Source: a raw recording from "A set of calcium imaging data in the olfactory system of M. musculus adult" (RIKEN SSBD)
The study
In vivo two-photon GCaMP imaging of the adult mouse olfactory system, from sensory neurons to mitral/tufted cells, comparing activity during nasal airflow and during odors at several dilutions.

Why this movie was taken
It is one trial of an acetophenone series (1:100, dilution inferred from the file name) in a living, tracheotomized mouse, with artificial sniffing at one cycle per 0.6 s (inferred). GCaMP3 reports calcium in mitral/tufted cells, inferred to be their dendrites in glomeruli. Both panels show the same 509 x 509 µm field (1.99 µm per pixel). Left: fluorescence in gray, fixed contrast, lightly smoothed. Right: dF/F against the mean of 48-53 s, 4 µm blur, detector offset not subtracted; black no change, red +30%, yellow +80%, white +150% or more, blue -25%, cyan -50%. The 88 frames, 0.429 s apart (3-frame running mean), cover 39.9-77.3 s of an 81 s recording. Stimulus times are not recorded; odor onset near 55 s is inferred from other trials of the series, and offset is unknown. There is no motion or bleaching correction. The scan is too slow to resolve sniffs, so fast flicker or banding may be aliasing. The trial was not chosen for its content and may be uneventful.

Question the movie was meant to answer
Does the calcium signal change around the inferred odor time, and if so where, in which direction and for how long?

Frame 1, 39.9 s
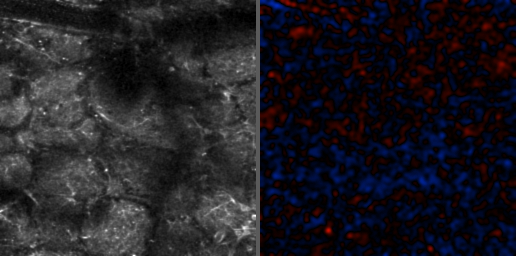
The mitral and tufted cells here rest in the glomerular layer of the olfactory bulb. Their GCaMP3-filled apical dendrites branch into tufts, which probably form the rounded, finely textured territories roughly 60-130 µm across, with brighter dendritic branches running through and between several of them. Dark seams probably hold periglomerular cell bodies, and the dark band and patch are probably blood vessels and their shadows.

In the mouse, sensory axons expressing one odorant receptor converge on each glomerulus and release glutamate onto these tufts, so calcium there reports the channel's drive after local inhibition. Periglomerular and short-axon cells can hold that output down or suppress it. Airflow alone can also drive sensory neurons, partly because they are mechanosensitive, so the pre-odor state under artificial sniffing need not be silent. Acetophenone will test which glomeruli rise above this airflow-driven level, and which fall below it.

For now, about 15 s before the inferred onset, no glomerulus stands apart from its neighbours: dF/F is weak, mottled and ignores glomerular borders. The broad, slightly negative band crosses many glomeruli along the scan lines, so it may be aliased sniff-locked activity or slight tissue motion rather than selective inhibition.

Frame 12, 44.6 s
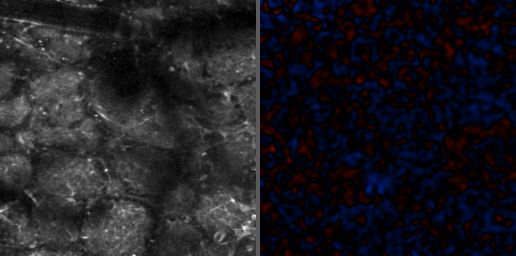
The mitral and tufted cells stay in their airflow baseline, about 10 s before the inferred odor, and no glomerulus settles into a sustained rise or fall. The broad negative band breaks up within about a second, which argues against lasting inhibition, although aliased sniff activity and tissue motion both still fit.

What remains is weak, wandering fluctuation, some of it in patches about as wide as a glomerulus. The dim tuft territory near the right margin is slightly raised around 42.5-42.9 s while tissue above it dips, and both differences have largely faded by 44.6 s. Neighbours differing in sign would fit separate receptor channels drifting in airflow drive or local inhibition, but changes this small and brief could equally be sniff cycles sampled at different phases, or noise. The dendritic texture holds its position, so large movement is unlikely. An acetophenone response will have to outlast and exceed this wandering.

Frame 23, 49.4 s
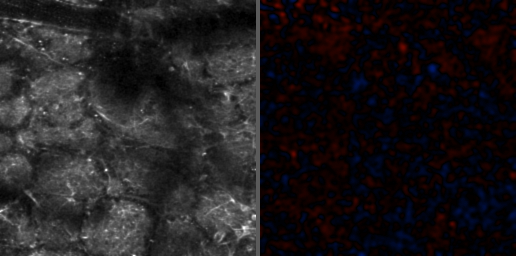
The mitral and tufted cells are still in their airflow baseline about 6 s before the inferred odor, and no glomerulus commits to a lasting change, but at least two follow a rhythm. The large, bright tuft at the lower edge, left of centre, peaks at about +2-3% near 45.5, 47.2 and 48.5 s and dips between, after earlier weak peaks near 40.8, 42.5 and 43.8 s. The bright tuft at lower right fluctuates with the same period.

The spacing, about 1.5 s, is what a 0.6 s sniff sampled every 0.429 s should alias to, so each artificial sniff is probably driving calcium in these two channels without odor. The rhythm fills the tuft outlines and is weak or absent in most neighbours, which fits airflow-sensitive receptor channels better than tissue motion. The running mean removes about four fifths of a rhythm this fast, so the real modulation is several times larger.

The upper right tissue is mildly low until about 46.8 s, then near or slightly above zero. That could be slow drift in drive or inhibition, but the overall calming after 48 s is expected, since dF/F is now measured inside its own reference window.

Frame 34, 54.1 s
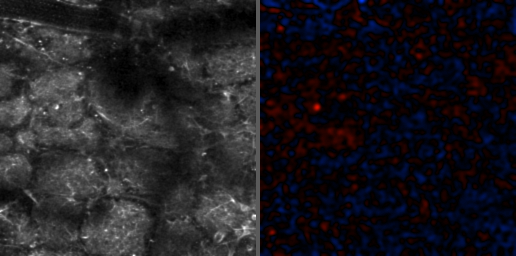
The mitral and tufted cells stay near their airflow baseline, and no glomerulus yet shows an unmistakable odor response. The weak rhythm of the large lower-edge tuft continues, with peaks near 49.8 and 51.5 s. A small, angular territory about 30 µm wide, wedged between the large tufts at lower left, rises by about 5-7% at 51.9-52.4 s and is gone by 53.2 s. That could be a spontaneous burst in a tufted cell or small tuft; in slices, external tufted cells burst without odor. The same territory dips by as much at other times in the baseline, however, so noise is not excluded.

The strongest local change is a compact spot about 13 µm across among the left-hand tufts. It climbs from about 52.8 s to roughly +20-28% by 54.1 s and brightens in raw fluorescence too. Its size fits a cell body or dendritic swelling, so one tufted cell may be firing before its neighbours. The elongated tuft nearby is only about 3% up, no more than its usual wandering. Since onset near 55 s is only inferred, this could be early drive, spontaneous activity or, for the spot, a small focal shift; persistence will decide.

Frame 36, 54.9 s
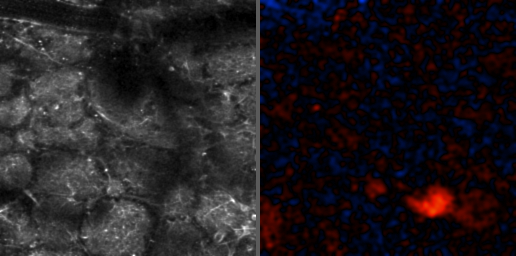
Mitral and tufted cells of one glomerulus have abruptly switched on, probably the first acetophenone response. Calcium in the dim tuft territory between the two large bright tufts at lower right is near baseline at 54.5 s, then rises by about 25% on average and up to 40% at its core by 54.9 s, and the territory visibly brightens in raw fluorescence. The running mean probably includes only one newly active frame, so the true jump may be larger. Strong, synchronous input from its receptor's sensory axons would explain such a sharp, territory-bound rise, close to the inferred onset.

The bright tuft to its right rises only weakly, perhaps a less sensitive receptor channel or out-of-focus signal. The small angular territory that flared at 52 s rises again, so either odor drive or another spontaneous burst is possible. Tissue at the lower left edge is also faintly raised.

The left-hand rise seen at 54.1 s has weakened, favouring wandering over early odor drive. Most other glomeruli stay near baseline, and persistence remains untested.

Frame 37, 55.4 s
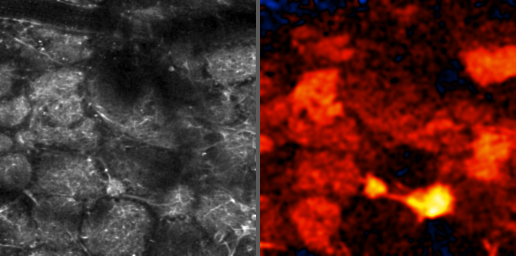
Acetophenone drive has probably now spread across many receptor channels: within one scan, mitral and tufted cell calcium rises in much of the field, in patches that follow tuft borders. The first responder still leads, at roughly +100% or more. The upper-left, upper-right and right-margin territories reach about +40-50%, and several others rise less. At a strong 1:100 dose, broad recruitment is plausible, with lower-affinity receptors lagging, though the running mean blurs the order.

The drive remains selective. The large bright tuft at the lower edge stays near baseline while the dim territory to its left rises, so resting brightness does not predict response. Faint haze elsewhere may be out-of-focus neuropil. No clear suppression appears.

The small angular territory is now strongly active and joined to the first responder by a thin, calcium-raised process. I earlier treated it as separate, but it probably shares that channel, perhaps as a satellite tuft or tufted-cell dendrite; a process merely passing by remains possible.

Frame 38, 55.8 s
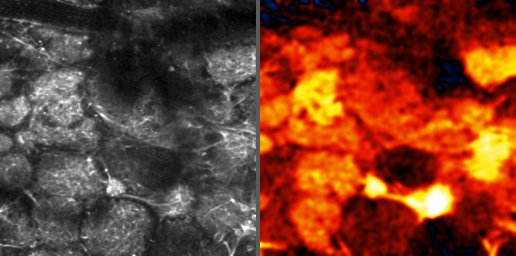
Acetophenone drive keeps building across the recruited channels without changing the map. The first responder reaches the +150% display ceiling, and the upper-left, upper-right and right-margin tufts roughly double, to about +80-100%. Most left-hand territories climb to about +40-60%. Because the territories rise together in their existing outlines, strengthening sensory input to each glomerulus fits better than activity spreading between them. The gradual climb may partly be GCaMP3 kinetics and the running mean stretching a sharper onset.

Non-responders now stand out. The large tuft at the lower edge, the bright one right of the first responder and a dim oval above the connecting process stay only slightly above baseline. Their receptors probably bind acetophenone poorly, or lateral inhibition offsets their input. None falls clearly below baseline, so inhibition is not demonstrated.

The angular territory and connecting process strengthen along with the first responder, supporting a shared channel.

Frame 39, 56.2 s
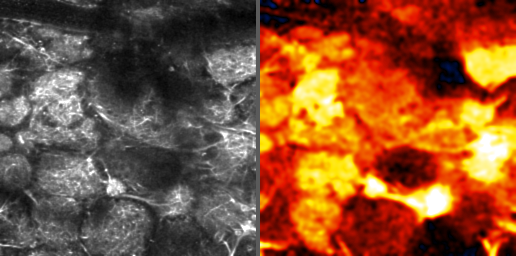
Acetophenone drive is still recruiting mitral and tufted cells, and the later channels are now catching up with the first responder. The right-margin tuft reaches the +150% display ceiling in places, and the small round tuft above it roughly doubles to about +90%. The upper-left and upper-right tufts pass about +95-100%, while left-hand territories reach about +60-80%. Continued sensory input, probably over successive sniffs, would explain the climb, along with slow GCaMP3 kinetics and frame averaging. The first responder and its angular partner are clipped in dF/F, but the raw fluorescence of the first responder grows little more, so it is close to its peak.

The dim oval stays near +10%, and the large lower-edge tuft and the bright tuft right of the first responder reach only about +20%, making the contrast between channels sharper.

No glomerulus is yet suppressed. The patch beside the upper-right tuft and the dim core of the tissue just below the first responder stay within about 2% of baseline while their surroundings brighten. They are better read as tissue that acetophenone has not recruited than as inhibited cells.

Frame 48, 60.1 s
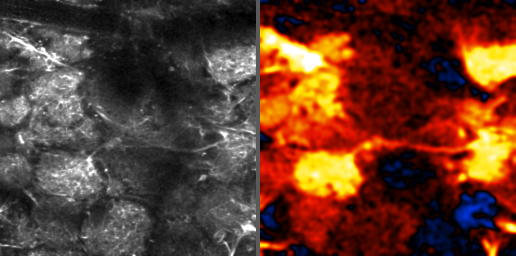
The glomerular channels now part ways: mitral and tufted cells in some hold their calcium high, others shut off and one falls below baseline. The first responder collapses from the display ceiling to roughly +50-60% by 57.1 s and is near baseline by 59.7 s. Its angular partner follows slightly later, strengthening the case for a shared channel. Odor cannot simply have stopped, since the upper-right, right-margin and left-middle tufts still average about +90-100% and the upper-left dendrites climb to the ceiling. The small tuft above the right-margin one halves to about +50%. A highly sensitive receptor overdriven at 1:100 would explain the short first response: in other work, glutamate input to some glomeruli adapts strongly at higher concentrations (PMC8059884), and sodium-channel inactivation is thought to limit sensory neuron firing to strong odor (PMC6045664). Local or presynaptic inhibition could also end it.

Broad central activity fades, leaving a thin active process between the left-middle and right-margin tufts, and forked processes at the lower right corner.

The bright tuft right of the first responder, raised by about 20% at 56.2 s, crosses baseline near 58.5 s and reaches about -10% by 60.1 s. Lateral inhibition could do this, but suppression of such cells usually comes with less glutamate input (PMC8059884), so lost airflow drive is at least as likely.

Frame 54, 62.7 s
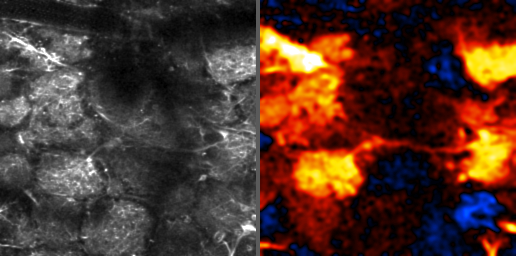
Mitral and tufted cells keep the split map and settle into a slowly declining plateau. The left-middle, right-margin and upper-right tufts each ease by about 15-20 points, from about +90-100% to roughly +70-80%, while the upper-left dendrites stay at the display ceiling. The small tuft above the right-margin one fades faster, to about +30%. GCaMP3 usually decays within about a second, so these cells are probably still being driven. Adaptation in the nose could explain the fade, as in other work where odor habituation of glomeruli reflected reduced peripheral input (PMC4585128). Presynaptic inhibition or some bleaching could add to it. No abrupt odor offset appears.

The beaded process between the left-middle and right-margin tufts dims but stays active, so it probably belongs to a cell driven through one of them.

The bright tuft right of the first responder remains suppressed and deepens from about -10% to -16%, now for nearly 4 s, while the forked processes at its edge stay strongly raised. This favours sustained inhibition or lost airflow drive over noise. The first responder itself sits at baseline, and only the tissue just below it (about -6%) and the dim oval (about -3%) slip further. Central activity also fades toward zero, so part of these dips may be a shared downward drift.

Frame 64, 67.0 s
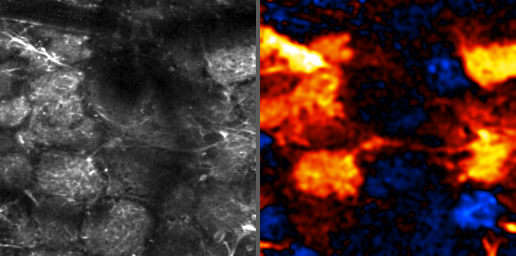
Mitral and tufted cells still follow the split map, but the excited channels now fade at different rates. The left-middle tuft loses about a quarter of its signal, from about +70% to +50%, while the right-margin and upper-right tufts lose only about a tenth and the upper-left dendrites stay at the ceiling. Bleaching alone or a shared odor offset would not easily explain such uneven decline. Channel-specific receptor adaptation or presynaptic inhibition fits better.

The excited tufts also ripple by a few percent, clearest in the upper-right tuft near 63.1, 64.8 and 66.1 s. That is the roughly 1.5 s period expected of an aliased 0.6 s sniff, so acetophenone drive is probably still arriving sniff by sniff. The connecting process dims along its thin middle, while its thicker part near the left-middle tuft stays more active, which weakly favours drive from that side.

The suppressed tuft beside the first responder's territory sinks slowly to about -19%, now for 8 s, without rebound. It has also lost the sniff rhythm it carried at rest, which the lower-edge tuft keeps. Lost airflow drive, or inhibition strong enough to block it, would do both. The patch beside the upper-right tuft deepens to about -12%. The dim oval and large lower-edge tuft lie just below zero, so shared drift or bleaching may add to the weaker dips.

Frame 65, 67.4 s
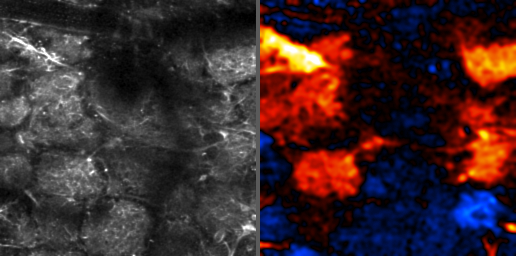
Mitral and tufted cells across the excited channels now lose calcium together, the first abrupt, shared fall since the response began. Within one scan the left-middle tuft drops from about +50% to +32%, the right-margin tuft from +65% to +43% and the upper-right tuft from +72% to +51%, and the upper-left tuft also falls. The upper-left dendrites stay near the display ceiling, and the small tuft above the right-margin one does not fall.

Unlike the earlier uneven fade, a step shared by separate receptor channels suggests that sensory input is weakening everywhere at once, probably odor offset about 12 s after onset. The running mean may hide a sharper drop, but a sampled sniff trough or slight focal shift could look similar, so persistence must decide.

The low patch beside the upper-right tuft moves halfway back toward baseline, as release from odor-evoked inhibition would predict. The suppressed tuft does the opposite, deepening from about -19% to -22%, and the large lower-edge tuft sinks from about zero to -6%. Both may be losing a little remaining odor drive, or out-of-focus light from active neighbours that had partly masked their true level.

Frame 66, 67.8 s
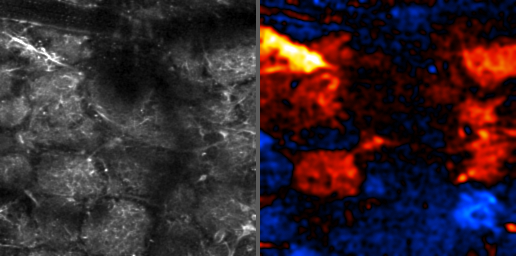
Mitral and tufted cells in most excited channels keep losing calcium, so the shared fall has continued into a second scan. The left-middle tuft drops from about +32% to +20%, while the upper-left, upper-right and right-margin tufts fade alongside it. This strengthens the case for odor offset over a single sampled sniff trough, though the running mean makes successive frames overlap, and a slight focal shift is still possible.

The shutdown is uneven. The upper-left dendrites remain near the display ceiling, where clipping hides part of their decay; in raw fluorescence they have begun to decline, but more slowly than the tufts. The thick part of the connecting process fades only gradually. The small tuft above the right-margin one, which had faded to about +20% during the odor, edges up to about +26% as its neighbours fall, an early hint of an off response.

Tissue between the upper-left and left-middle tufts slips just below baseline, perhaps because fading excitation uncovers inhibition or bleaching drift. The suppressed tuft deepens again, to about -25%, so odor offset is not releasing it and may instead be removing weak drive or stray light that partly masked its low state.

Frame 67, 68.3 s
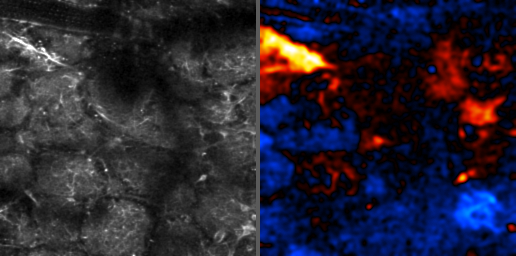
Mitral and tufted cells in the main excited channels have now almost shut off, within three scans of the first shared drop. The upper-right tuft collapses from about +33% to near baseline, and the right-margin and left-middle tufts keep only weak signal in a few dendritic strands. Odor offset near 67 s is now the best reading. GCaMP3 decay and the running mean could account for the graded fall.

Some cells do the opposite. The small tuft above the right-margin one rises again, to about +31% from a low near +20% late in the odor, and a compact, probable cell body at the latter's lower edge turns upward from about +46% to +57%. A new rise as the odor ends fits an off response or rebound better than lingering drive. The upper-left dendrites stay high, falling only slowly.

The previously low patch beside the upper-right tuft now rises to about +15%, beyond simple recovery, which also suggests rebound after inhibition or an off response. The tissue below the upper-left dendrites instead falls below baseline, perhaps post-odor inhibition or bleaching. The suppressed tuft reaches about -27%, so odor offset has not yet released it.

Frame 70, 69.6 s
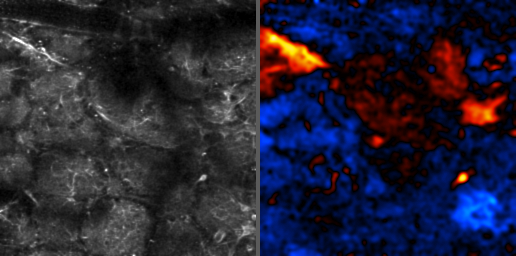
Mitral and tufted cells are leaving the odor state along separate paths: the main excited channels finish shutting off while other cells rise again or begin a weak new response. The left-middle and right-margin tufts are now mostly at or slightly below baseline, except for a few dendritic strands. With no recovery for over 2 s, a single sampled sniff trough can no longer explain the fall.

The upper-left dendrites finally drop off the ceiling, mostly between 68.3 and 69.1 s, about a second after the tufts, then level off near +65-75%. This plateau is too slow for GCaMP3 decay alone, so lingering drive or firing is likely. The small tuft above the right-margin one holds a renewed +35%, and the probable cell body climbs to about +80%, almost double its level at the first shared drop. These look like off responses or rebound, timed to the shutdown.

The large central territory beneath the vessel shadow, near zero late in the odor, rises to roughly +5-10% behind a sharp tuft border. The patch beside the upper-right tuft peaks near +18% at 68.7 s and begins to ease. Both fit release from inhibition or an off response, though a slow focal shift remains possible. The suppressed tuft stays near -27%, unreleased.

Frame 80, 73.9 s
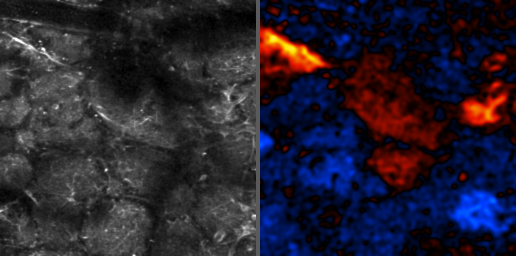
Mitral and tufted cells of two neighbouring glomeruli now build a delayed post-odor response while other after-activity stops. The large central territory climbs to about +10-15% by 71 s and holds. The smaller tuft just below it follows, faint at 70.9 s and equally raised by 73.9 s, with the seam between them near baseline. These separate, border-bound time courses make a slow focal shift less likely and favour gradual release from inhibition. Alternatively, falling acetophenone may let sensitive receptors recover from overdrive.

The patch beside the upper-right tuft returns to baseline by about 72.6 s, so its off response or rebound lasted only some 4-5 s. The probable cell body near the right-margin tuft peaks near +90% at 70.9 s, stays bright until 71.7 s, then fades within about 2 s, roughly as expected when firing stops and GCaMP3 unbinds. The small right-hand tuft holds its renewed rise near +35-40%, and the upper-left dendrites decline only slowly, some 6 s after the inferred offset, probably through continuing drive.

The suppressed tuft remains near -26% until about 73 s and shows only the first sign of easing, which weakens odor-locked inhibition and favours lasting inhibition, lost airflow drive or a local focal change.

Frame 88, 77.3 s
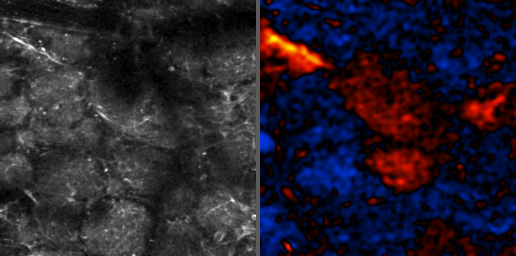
The mitral and tufted cells of the suppressed tuft finally recover, about 8 s after the inferred odor offset. Their calcium is still near -22% at 74.3 s, then climbs steadily to about -5% by 77.3 s, when the tuft nearly matches its mildly negative surroundings, and it brightens in raw fluorescence too. This weakens my earlier suggestion of a lasting change. Slowly decaying inhibition, or airflow drive returning as sensory neurons recover from acetophenone, fits better, although a small focal shift remains possible.

The tissue just below the first responder's territory also returns to baseline, but the first responder itself stays about 6% low, so recovery is not general.

The small tuft on the right holds until about 75.6 s, then halves from about +40% to +20%, so its post-odor response is ending. The upper-left dendrites remain near +50%, with a faint ripple near the sniff-alias period that they lacked at rest, so sniff-driven input, perhaps from odor still held at the receptors, probably sustains part of their signal. The two central tufts remain raised, the lower one now the stronger. Acetophenone has therefore left channel-specific effects that outlast its probable presence by at least 10 s.

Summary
Sensory neurons sharing one odorant receptor converge on a glomerulus and excite mitral/tufted cell tufts, while local interneurons can limit that output. GCaMP3 calcium therefore reports each channel's net drive.

From 39.9 to 54.5 s, activity was weak, but two bright tufts fluctuated every 1.5 s, the period expected of an aliased 0.6 s sniff, so airflow alone probably drove them. At 54.9 s one dim glomerulus switched on, probably driven by acetophenone, and within 1.3 s many others joined. By 60.1 s the map had split. The first responder had shut off, the left-middle, right-margin, upper-right and upper-left structures stayed strongly active, and the bright tuft beside the first responder fell about 10%, later 19% and, after the odor, 27%. It also lost its sniff rhythm. The excited channels faded unevenly, probably through adaptation or presynaptic inhibition.

A shared fall from 67.4 s, nearly complete by 68.7 s, probably marks odor offset. The upper-left dendrites stayed active, while a small right-hand tuft, a probable cell body and a patch beside the upper-right tuft rose again, and two central glomeruli developed delayed rises. The suppressed tuft recovered mainly between 74.3 and 77.3 s.

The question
The movie answers this largely. Calcium clearly changes near the inferred odor time, from 54.9 s. Increases follow tuft borders. They last about 2-5 s in the first responder, about 12 s in the main channels, and beyond 77.3 s in the upper-left dendrites. Decreases are fewer: one tuft is low from about 58.8 s until nearly 77.3 s, and weaker dips occur nearby. The central rises begin around 69 s and persist at 77.3 s.

Two other 1:100 trials of the same field repeat the broad onset, the first responder's collapse, the shared fall and the late rises at nearly the same times, so these events are locked to the stimulus, although the first responder leads clearly in only one of them. Stimulus times are unrecorded and no odor-free trial was compared, so odor and offset remain inferred. Clipping hides peak sizes, the unsubtracted offset makes percentages underestimates, and bleaching or focal drift could explain mild late negatives, including the left-middle tuft's.

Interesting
1. The first responder starts earliest but collapses while its neighbours stay active. Depolarization block of highly sensitive sensory neurons, or strong inhibition, could cause this. The collapse is certain and the mechanism unsure. In other work, the most sensitive glomeruli were those whose output fell most at high concentration, which was modelled as inhibition (PMC11908152, a preprint). A dilution series should lengthen the response if overdrive is responsible; imaging axon terminals and blocking GABA-B receptors would test presynaptic inhibition.

2. The suppressed tuft loses its resting sniff rhythm as it dips, in all three trials. Lost airflow drive or complete inhibition would both do this; other work found that suppressed mitral/tufted calcium nearly always came with reduced glutamate (PMC8059884). I am confident of the lost rhythm and unsure of the cause. Glutamate imaging on the same tuft would decide. The lower central glomerulus, which overlaps the weakly dipping dim oval, may instead show rebound.

3. The upper-left dendrites stay bright about 10 s after the shared shutdown, far longer than GCaMP3 decay, and keep a faint ripple near the sniff period that they lacked at rest. Lingering odor at sensitive receptors therefore fits better than impaired calcium clearance alone. Persistence is clear, its cause likely but unproven. Cell-attached recording and terminal imaging during rapid odor washout would test it.

